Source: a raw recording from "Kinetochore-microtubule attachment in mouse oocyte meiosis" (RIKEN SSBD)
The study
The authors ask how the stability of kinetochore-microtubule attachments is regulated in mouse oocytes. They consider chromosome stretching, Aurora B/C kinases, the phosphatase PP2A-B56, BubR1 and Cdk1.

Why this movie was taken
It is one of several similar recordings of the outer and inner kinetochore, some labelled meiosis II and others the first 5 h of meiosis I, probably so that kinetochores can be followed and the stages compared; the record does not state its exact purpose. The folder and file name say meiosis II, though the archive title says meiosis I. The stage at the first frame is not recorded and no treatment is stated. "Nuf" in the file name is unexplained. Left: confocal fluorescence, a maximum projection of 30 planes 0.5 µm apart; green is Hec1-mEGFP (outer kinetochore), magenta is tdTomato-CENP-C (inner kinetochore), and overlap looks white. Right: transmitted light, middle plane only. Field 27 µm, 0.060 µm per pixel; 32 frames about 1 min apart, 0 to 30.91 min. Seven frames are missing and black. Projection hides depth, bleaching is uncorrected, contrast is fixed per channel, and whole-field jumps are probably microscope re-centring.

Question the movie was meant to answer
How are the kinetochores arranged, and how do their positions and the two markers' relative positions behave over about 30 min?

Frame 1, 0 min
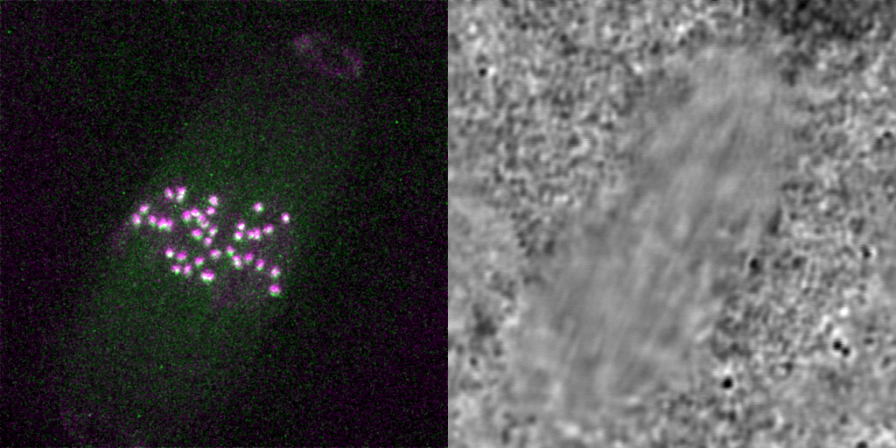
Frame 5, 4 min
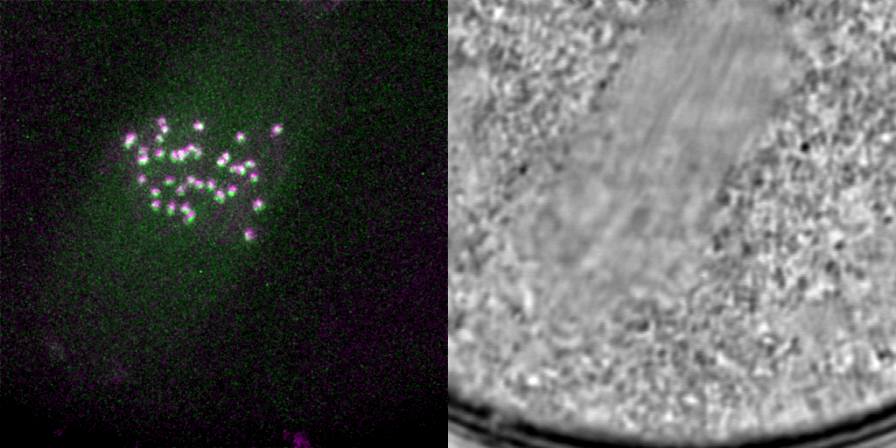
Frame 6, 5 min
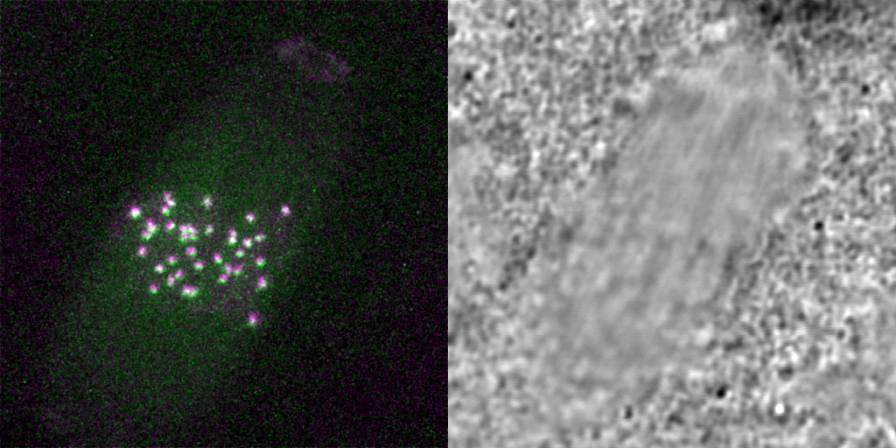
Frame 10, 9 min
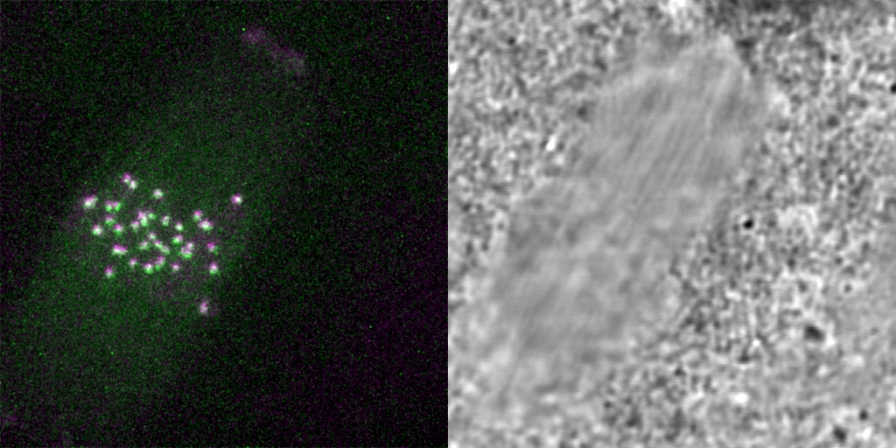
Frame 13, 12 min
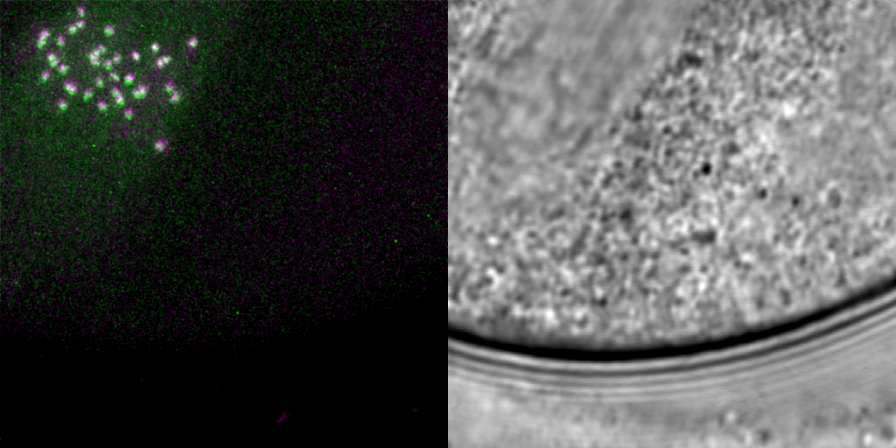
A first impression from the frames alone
A possible kinetochore pair that stretches apart and then relaxes without anaphase. Seen: the two kinetochores go from about 4.4 µm apart at 0 min to about 6.9 µm at 5-10 min, 5.4 at 22, 6.1 at 24 and 5.0 at 31 min. The spindle does not elongate and the rest of the belt keeps its arrangement. Established: cohesion links partner kinetochores until anaphase, and the study asks about chromosome stretching. Inference: if they are partners, one chromosome is stretched and relaxed reversibly by more than 2 µm while its neighbours are not, which would make it unusually compliant or weakly joined. The pairing is a guess.

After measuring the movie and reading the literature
Stretching kinetochore pair is probably two separate chromosomes
In one mouse oocyte, two kinetochores at the edge of the chromosome belt do move apart by 2.5 µm and partly come back, but one of them keeps a steadier distance from a different, oppositely facing kinetochore, so the two are probably not partners and no single chromosome is shown to stretch.

The tests that would settle this, depth tracking and a chromatin label, could not be run. Everything below concerns one pair in one oocyte, seen in projection.

Partner kinetochores face opposite poles and are tied by cohesion until anaphase. The first reader saw two kinetochores at the belt's edge separate and partly return, and proposed one reversibly stretched chromosome.

The distance change is real. It rises from 4.40 µm at 0 min to 6.90 at 5 min and 6.91 at 10 min, then falls unevenly to 5.38 at 22 min and 4.99 at 31 min, with 6.12-6.27 in between. Both markers agree within about 0.1 µm. It is unusual: the largest range of 57 pairs at similar separation. Field jumps and bleaching cannot produce it. Projection could contribute, although axial spread of the other kinetochores stays steady.

The partnership is not supported. Hec1 displacement from CENP-C shows which way a kinetochore faces; in this movie it follows position along the spindle (r 0.63). The upper kinetochore faces up (+37 nm), and another about 3.2 µm away faces down (-39 nm). Their separation vector is the steadiest of 77 pairs at similar distance, and their axial positions correlate at 0.76, early and late. None of 32 same-facing close pairs matches either value. As the outlier moved about 1.6 µm toward its pole, this steady duo moved about 1 µm the other way. Inference: two chromosomes moved relative to each other, about 75%.

Several measurements weaken this. The steady duo correlates only modestly step by step (0.38; 7 of 32 same-facing pairs do as well). The companion is lost after frame 27, and no spot then lies within 0.6 µm of its predicted place. Their 3.2 µm spacing is long for meiosis II, where 1.6 ± 0.2 µm is reported (PMC6680117). The proposed pair's early anticorrelation (-0.71) fits stretching as well as separate movement, and later it weakly co-moves (+0.43). Polarity did not replicate in three other movies.

The outlier's own partner is unknown. Its neighbour, 1.09 µm away at first, reaches 3.80 µm and returns to 1.62; stretching there is not excluded, but the two are uncorrelated and the track becomes ambiguous.

Neighbours are not static: the median near pair changes by 1.25 µm, and some arbitrary pairs exceed 2 µm in all three other MII-labelled movies. Separate chromosome movement in living oocytes is already described (PMC6680117). The source paper could not be read. The cause of the movement, and the meiotic stage, remain untested.

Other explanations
A. 13 and 0 are partners, reversibly stretched, about 10%. For: opposite facing in frames 1-7 (-42 and +31 nm), early anticorrelated motion, later weak co-movement (+0.43). Against: 0 has a steadier opposite-facing partner candidate; 13's offset turns sideways from frame 10 (axial about 0, across -32 to -42 nm); averaged over time 13 is only weakly oriented (-11 ± 6 nm).
B. 13 and adjacent track 5 are partners, 1.09 µm opening to 3.80 (frame 19), 1.62 in frame 30: about 10%, compatible with the main view of kinetochore 0. For: opposite early offsets (-42, +17 nm); the set 0-17 plus 5-13 has the lowest summed SD of three pairings (1.16 against 1.46, 1.55 µm), but that comes from 0-17. Against: 98 of 100 pairs of similar separation are steadier, axial r -0.15, 5's offset fades, and track 5 merges with 13's spot in frame 32. A truly stretching pair would also be unsteady, so this is not excluded.
C. Depth tilt of one chromosome: not excluded by projection. The change is along the spindle axis (4.0 to 6.7 µm) and belt spread is steady, so as the whole cause about 5%.
D. Post hoc selection: tracks 0, 5 and 13 make the three largest ranges among the near pairs; this applies with any rival.
E. Noise, bleaching, field jump: excluded by two-channel agreement on within-frame distances.

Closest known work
Nearest opened: PMC6680117 (passages). It tracks all 40 centromeres of 20 chromosomes in 3D in live mouse MII oocytes and reports changing individual inter-centromere distance and orientation, mean 1.6 ± 0.2 µm. Same: live kinetochore distances in mouse oocytes. Differs: true pairs; no 2.5 µm reversible excursion in the passages read. Left as new here: nothing established, only an unverified pair.
PMC12457643 (opened, passages): mouse MI; no spatial bias of homologue stretching in controls; states that oscillations are more pronounced in the inner than outer plate, citing Takenouchi 2024 (not opened). The mobile spots here are at the flank, which does not match that trend.
PMC7363986 (opened, passages): bivalent stretching and attachment in vitrified oocytes; no such event in the passages read.
Not opened, abstracts only: PMC2615114 (Drosophila achiasmate homologues separate and rejoin), PMC3149067 (chromatid cohesion loss in prolonged metaphase), PMC5454377 (aged mouse MII premature separation).

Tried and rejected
First registration failed at frames 12-13, redone. CENP-C haze in the main movie was too diffuse to link kinetochores, though it marks bivalents clearly in the meiosis I movie L2. Nearest-neighbour spacing in L2 (1.0-1.5 µm medians) mixes neighbours with foreshortened bivalents and could not fix the stage. Spot intensities (0.88-1.19 for tracks 0, 5, 13, 17) did not discriminate. Hec1 polarity worked in the main movie (r 0.63 a check, 0.76) but not in L7, L20, L25 with the automatic axis (r 0.21, 0.20, -0.05), so polarity is unreplicated. Vector steadiness does not separate opposite- from same-facing pairs on average (2.5-4 µm medians 0.55 and 0.56); only the extreme tail is informative. Circular shifts (0 of 20 for 0-17) are a weak test for short, smooth tracks.

